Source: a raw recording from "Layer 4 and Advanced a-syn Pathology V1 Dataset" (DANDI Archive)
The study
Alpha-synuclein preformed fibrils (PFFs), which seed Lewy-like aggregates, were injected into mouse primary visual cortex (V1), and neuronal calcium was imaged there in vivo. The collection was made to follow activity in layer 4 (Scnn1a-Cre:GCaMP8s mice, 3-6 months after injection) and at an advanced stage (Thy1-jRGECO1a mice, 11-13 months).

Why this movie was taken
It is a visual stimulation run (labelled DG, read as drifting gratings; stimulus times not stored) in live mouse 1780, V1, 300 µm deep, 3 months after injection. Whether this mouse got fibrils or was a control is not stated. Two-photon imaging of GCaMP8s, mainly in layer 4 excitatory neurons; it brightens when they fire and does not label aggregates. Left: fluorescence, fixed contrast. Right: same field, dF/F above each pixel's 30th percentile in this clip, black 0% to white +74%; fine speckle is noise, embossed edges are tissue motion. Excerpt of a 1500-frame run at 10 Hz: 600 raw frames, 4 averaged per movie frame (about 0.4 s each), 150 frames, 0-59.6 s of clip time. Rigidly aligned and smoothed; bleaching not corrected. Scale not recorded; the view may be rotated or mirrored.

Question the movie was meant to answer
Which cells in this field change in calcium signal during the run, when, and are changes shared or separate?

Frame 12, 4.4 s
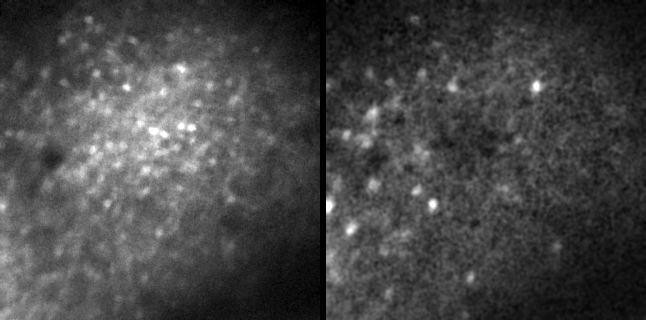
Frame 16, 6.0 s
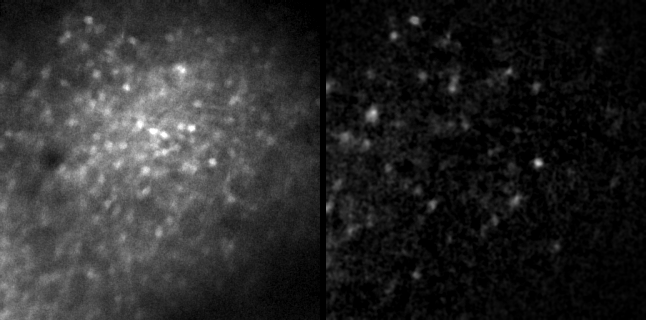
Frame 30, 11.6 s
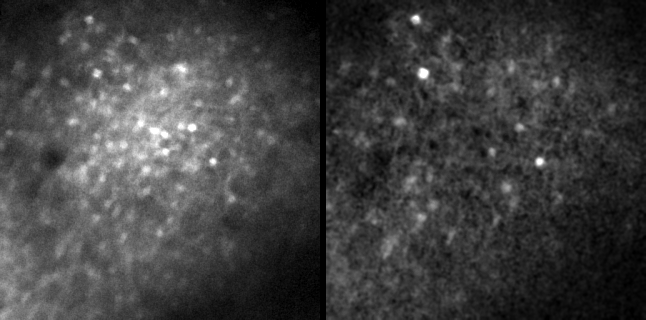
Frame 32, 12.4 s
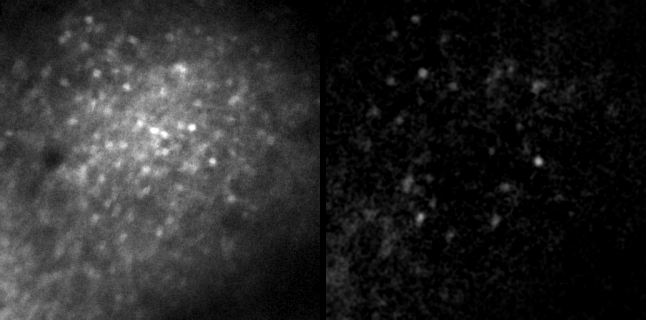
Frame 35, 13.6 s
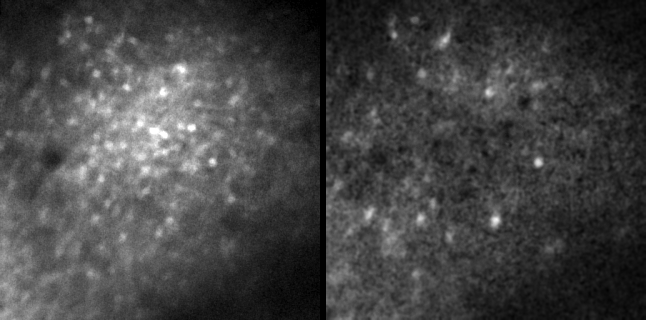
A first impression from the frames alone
The constellation of about 3-5 s appears again as a group near 28-30 s. Seen: at 3.2-4.8 s the edge neuron, the lower-tissue neuron and the neuron below the vessel are bright together, with a weaker cell further down and a patch beside the vessel. At 28.8-29.6 s the same positions light up again, with similar relative placement. In several sampled frames between (8.4, 18.4 and 20.4 s) the edge and lower-tissue neurons are not distinct. The earlier notes treat these two episodes as unrelated. Inference: the lag of about 25 s is close to six 4 s cycles, so one stimulus condition may have returned and recruited the same tuned subset. A spontaneously reactivated recurrent assembly, or return of a slightly different imaging depth, would look alike.

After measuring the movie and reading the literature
The same five spots brighten together twice
Five spots in mouse visual cortex brightened together about 4 seconds into the clip and again near 29 seconds, more weakly in four of them and within a longer active period, but without a record of the stimuli nobody can tell from this clip whether a visual stimulus brought them back.

The test that would decide the cause, alignment to the logged grating order over all 1500 frames, cannot be run: the stimulus times are not stored. What follows is about what was seen.

The first reader saw a group of sites near a vessel light up at about 3-5 s and again at 28-30 s. That is correct. All 5 of 5 named sites exceed five noise units together in only four of 150 frames: 3.6, 4.0, 4.4 and 28.8 s. They are the same positions, they survive subtraction of surrounding tissue, and the image moves by at most 0.4 px. Averaging four raw frames could blur order within 0.4 s but could not create this.

The return is not a faithful copy. Four of five sites are smaller the second time, the patch larger. At lower thresholds the sites are jointly raised at 26.0-29.6 s too, with four of five from 24.0 to 33.2 s, and their maxima are staggered from 24.0 to 35.2 s. Of 28 ROIs active first, 8 are among the 18 active second, against 3.1 expected. Without the named sites and patch that excess is not significant (p 0.28), yet graded similarity among the remaining ROIs stays above shifted traces in three of four detrendings. Overlaps this strong occur in 2.2% of 861 window pairs, twice the chance rate, and the best pair is no better than chance.

Did one grating return? Some evidence agrees: the peaks are 24.4-24.8 s apart, near six 4 s cycles; the matching cycles correlate at 0.12-0.30 in all ten phases; both grating runs of this mouse carry a 4 s brightness rhythm. Other evidence does not: across the clip the six-cycle lag is -0.133 (p 0.995), and two further grating runs lack the rhythm. The lag test would miss a single weak repeat. I cannot tell, and give this about 22%.

A return of depth is unlikely but not settled: two structural measures favour it slightly, while the independent step axis points the other way.

I commit to ordinary, variable co-activity of a few neighbouring cells (about 55%, inference). Strong overlaps exceed chance in three of five other movies, one of them spontaneous, but not in this mouse's spontaneous run. Nothing can be tied to fibrils, as injection status is unknown. Recurring V1 ensembles are already published (PMC8376248); two episodes in one movie add no new kind of result.

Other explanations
(a) One grating condition returned. The test needed, alignment to the logged grating order, cannot be run. For: the group's peaks are 24.4-24.8 s apart, near six 4 s cycles. The cycle vectors holding the first episode and the one six cycles later correlate at 0.12-0.30 in 10 of 10 phases. A 4 s brightness rhythm is in both grating runs of this mouse (4 s autocorrelation 0.20, 0.43). Lag 23.6 s is nominally raised (0.050, p<0.005; 24.0 s p 0.07). Against: lag six cycles averaged over the whole clip is -0.133 (p 0.995); lags 24.4-25.2 s p 0.36-0.89; peaks are staggered over several cycles; the rhythm is absent by autocorrelation in the two other grating runs (-0.02, -0.07) as in both spontaneous runs (-0.02, -0.18). These averages are blunt: planted groups of six cells were found at 10 noise units but not at 5. About 22%.
(b) Recurrent assembly re-engaged irrespective of stimulus. For: covariation; strong overlaps also exceed chance in 1 of 2 spontaneous runs. Against: none in this mouse's spontaneous run (0 of 245 pairs). About 13%.
(c) Return of the same depth. For: slow drift and a step at 46-50 s; on the early-to-late axis the second episode (0.01) is closer to the first (-0.23) than the interval is (0.24) (confounded because that axis includes the first episode); first-episode structure is slightly nearer the second (0.979) than three of four samples between (0.973, 0.979, 0.974, 0.977). Against: on the independent step axis the order reverses (0.46, 0.59, 0.28). Not calibrated. About 6%.
(d) Neuropil, display or in-plane motion. Against: checks. About 4%.

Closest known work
Nearest: PMC8376248 (passages read): ensembles in mouse V1 layer 2/3, spontaneous and evoked, recurring within and across sessions, tested with circular shifts. Same: small co-active sets seen again. Differs: layer 2/3, many repeats, formal detection. Left as new: at most one repeat in layer 4 excitatory cells of one fibril-study mouse of unknown treatment, which is not a new kind of result.
PMC8397766 (passages read): V1 grating responses stable across sessions, 12 directions in order for 8 repeats, trial-to-trial variability noted. It would be the ordinary account if one condition returned. Differs: known stimuli; its timing (2 s plus 4 s grey) is not this run's.
PMC8643497 (passages read): striatal fibril seeding raised whisking-linked pairwise correlation in S1 layer 2/3. Differs: region, layer, no pattern recurrence, known controls.
PMC7092962 (searched passages only; abstract): more grating-responsive neurons towards layer 4. Differs: no recurrence.
PMC11015011 (abstract only): ensembles in mouse V1 during visual stimulation.

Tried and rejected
My first draft called the second event 'not discrete' and said the rest of the pattern does not return; a check narrowed both. Whole-run correlation matrix: dominated by slow change, so repeated with detrending. With 16 s median detrending no ROI was above z 3 in both windows (19 and 2, none shared), but that filter removes the slow rise, so it is not used as disproof. Early-to-late depth axis: includes the first episode; replaced by the 46-50 s step axis. Registration with the same mouse's other movies failed. Planted repeats served as positive control. The circular-shift null shows 4 s ripples in several movies, so peaks at multiples of 4 s in a check were read cautiously. Averaging and excerpting: each frame is 4 raw frames (0.4 s), which can merge quick successive firing into apparent joint activity, but cannot make five separated sites brighten at two times 24 s apart; 600 of 1500 raw frames allow no count of further repeats. The sampled stills hid the 24-36 s rise.

